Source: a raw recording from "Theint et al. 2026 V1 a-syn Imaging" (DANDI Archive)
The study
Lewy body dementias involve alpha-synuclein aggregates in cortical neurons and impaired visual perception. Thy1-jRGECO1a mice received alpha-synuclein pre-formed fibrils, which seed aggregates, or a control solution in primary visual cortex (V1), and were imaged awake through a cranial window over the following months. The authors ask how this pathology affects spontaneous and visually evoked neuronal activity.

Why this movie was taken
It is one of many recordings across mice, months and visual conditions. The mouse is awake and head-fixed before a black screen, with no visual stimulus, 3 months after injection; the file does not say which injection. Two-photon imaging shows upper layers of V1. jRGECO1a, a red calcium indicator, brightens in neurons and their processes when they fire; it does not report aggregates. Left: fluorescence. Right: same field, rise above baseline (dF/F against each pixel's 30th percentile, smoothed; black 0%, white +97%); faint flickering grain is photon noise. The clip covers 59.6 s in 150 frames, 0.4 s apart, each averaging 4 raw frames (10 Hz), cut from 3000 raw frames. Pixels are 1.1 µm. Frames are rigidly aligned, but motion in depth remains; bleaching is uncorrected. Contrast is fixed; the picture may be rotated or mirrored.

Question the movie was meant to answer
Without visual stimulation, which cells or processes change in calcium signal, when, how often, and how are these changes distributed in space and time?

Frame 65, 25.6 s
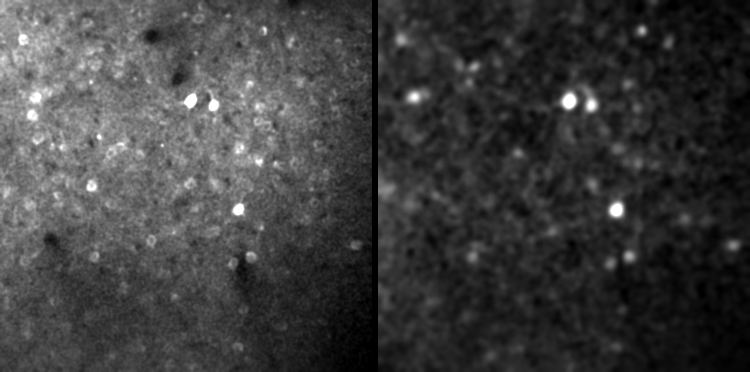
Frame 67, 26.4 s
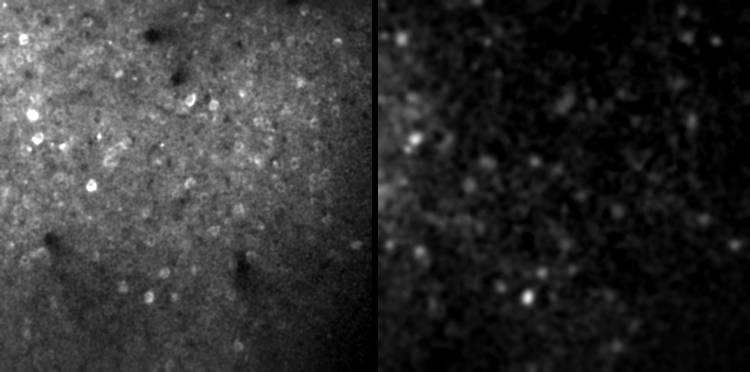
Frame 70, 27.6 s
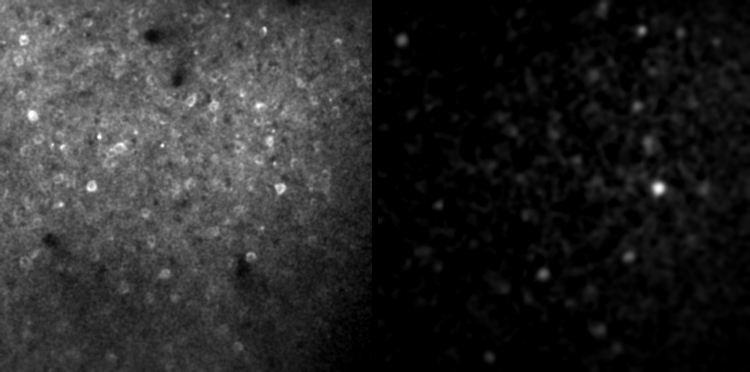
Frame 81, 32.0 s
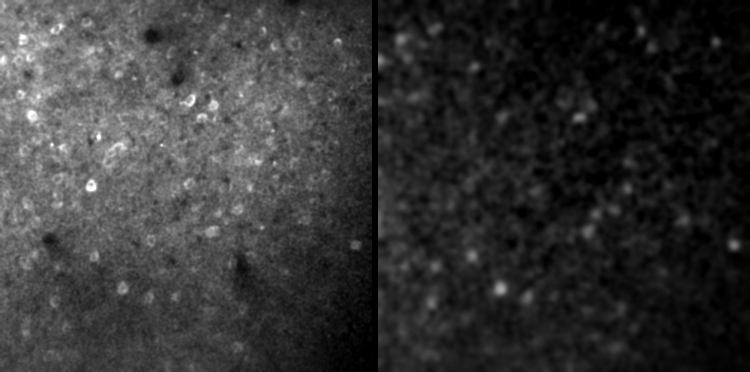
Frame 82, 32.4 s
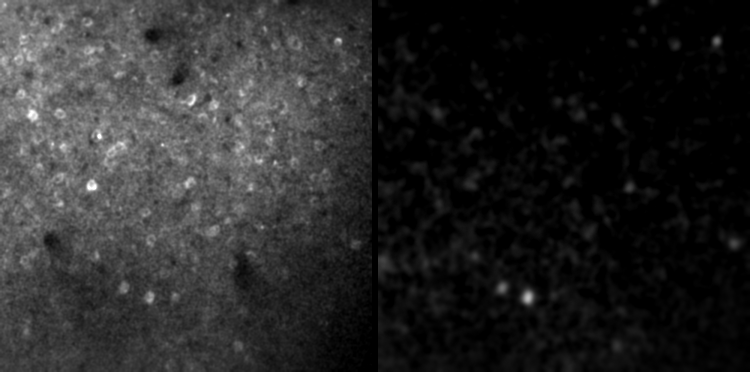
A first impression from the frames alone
A possible recurring ensemble: the same distant soma rises around four of the dominant neuron's bouts. Frames: when the dominant neuron bursts at 25.2, 35.2-35.6 and 48.0 s, a soma at what looks like the same site toward the upper edge is also raised. It is weak at 25.2 s, strong at 35.6 s (the frame after the first peak) and strong at 48.0 s; a weak spot is there again at 59.6 s. None of these frames begins with an abrupt plane shift except possibly around 25.6 s. The notes treated each coincidence as a single event. Inference: repeated pairing of non-adjacent cells fits shared input or a small assembly more than chance, but the identity of the weak spots and the true chance level were not measured.

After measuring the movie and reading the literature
Two distant V1 cells sometimes fire together
In one minute from a resting mouse's visual cortex, a cell about 90 µm from a very active cell often brightened during its bursts, but in one of the four noticed pairings the bright spot was mainly another cell, and the match is no better than expected after choosing among 184 possible partners.

Two things come first. The decisive test, all 3000 raw frames at 10 Hz, could not be run, and the test for a special partnership came out against the claim.

What is seen. A very active neuron, D, bursts repeatedly, and a ring-shaped soma about 90 µm away, A, is raised around 4 of 4 named bouts. In 1 of the 4 (48.0 s, frame 121) the bright spot is chiefly a different soma, B, 8 px from A. B reaches 0.96 there and A 0.42; B is otherwise unrelated to D. So the reader's single "strong" recurring soma is two cells.

How tight is it? 6 of 10 A bouts overlap D, against 3.4 expected (p 0.053). A fires strongly at frame 133 without D, and D's long bout at 31-35 has no A bout. The frame-by-frame correlation is 0.33, p 0.007 for this one pair, and 0.25 after removing image and brightness changes. Frames 1-60, outside the claim, give 0.31, p 0.038, though A was chosen by a reader who saw the whole clip. Leaving out the frames in and beside the named bouts reduces it to 0.09, p 0.21.

Is the pair special? Not measurably. Among 184 possible partners, a match as good as A's arises in 37% of shifts, and 74% after nuisance regression. D has 5 partners above r 0.25 against 3.8 expected. In the field, 507 of 16,953 distant pairs are as correlated; this excess roughly halves after nuisance removal and falls to 139 on ranks, so part of it comes from single large events and shared image changes.

I therefore favour an ordinary, loosely co-active pair picked out from many. Shared drive from arousal or movement is possible, but removing the fraction of active cells does not change the pair's correlation, which speaks against a field-wide drive. Cause is untested. The claim covers one pair in one minute of one mouse.

Could processing have made it? Averaging four frames hides lags under 0.4 s and can make successive events look simultaneous; display saturation flattens D in 17 frames; the excerpt is a fifth of the recording. Alignment and averaging would not create a resolved ring 90 µm away.

Nearest known work opened is PMC8376248, which shows spontaneous co-active ensembles in awake V1; nothing is left as new. The source preprint could not be opened and the injection is unknown, so nothing bears on synuclein.

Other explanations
1. Shared fluctuating drive (arousal, movement, common input). For: correlated distant pairs exceed shifts in this field even after removing image components, brightness, image quality and active-cell fraction (248 of 16,953, 1.5% against 0.34%). Against: D and A hardly follow the active-cell fraction (r 0.16 and 0.07), and removing it leaves their r at 0.32, so a field-wide drive does not account for this pair. No movement or pupil data. About 14%.
2. Small assembly or input specific to D and A. For: overlap in both parts of the clip. Against: corrected p 0.37, each cell also active alone, no hub-like partner count. About 4%.
3. Plane shift, brightness, averaging or light bleed. For: depth motion remains, and regression lowers r from 0.33 to 0.25. Against: image similarity at events is 0.85-0.87, median 0.86; A is a resolved ring 90 µm away; r rises to 0.35 without the worst frames. About 2% for the brightenings themselves.

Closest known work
PMC8376248 (passages read) is nearest: spontaneous ensembles in awake mouse V1 layer 2/3, with pair co-activity judged by circular shifts. Same phenomenon and test; it uses GCaMP6 over many days, without synuclein. Nothing is left as new here.
PMC4338011 (passages read): awake V1 spontaneous pair correlations average about 0.02 and weaken with distance; population averages, not one pair.
PMC8643497 (passages read): fibril-seeded mice, somatosensory cortex; pair correlations unchanged at rest, raised during whisking. Different area and injection site.
PMC5911487 (search opening only): whether driving one V1 pyramidal cell recruits others; not opened.

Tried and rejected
The decisive test, co-event rate over all 3000 raw frames at 10 Hz, could not be run: only 150 averaged frames, 20% of the recording, were available. B as partner: r 0.07, p 0.29. Plane shift as sole cause: not supported. Ordered lag: cross-correlation peaks at 0 and is equal at ±0.4 s, too coarse to exclude a shorter lag. Shared field-wide drive: my earlier favourite, demoted because removing active-cell fraction leaves r 0.32. The field-wide excess of correlated pairs is partly outlier- and nuisance-driven: 507 pairs fall to 248 after regression, 281 after clipping peaks and 139 on ranks, each still above its shifts. Positive control: ROIs found independently on D's soma correlate 0.94 and 0.85 with D; the partner test does detect other cells, with 73 of 186 having a best partner beyond shifts at p 0.05, D not among them at p 0.21.

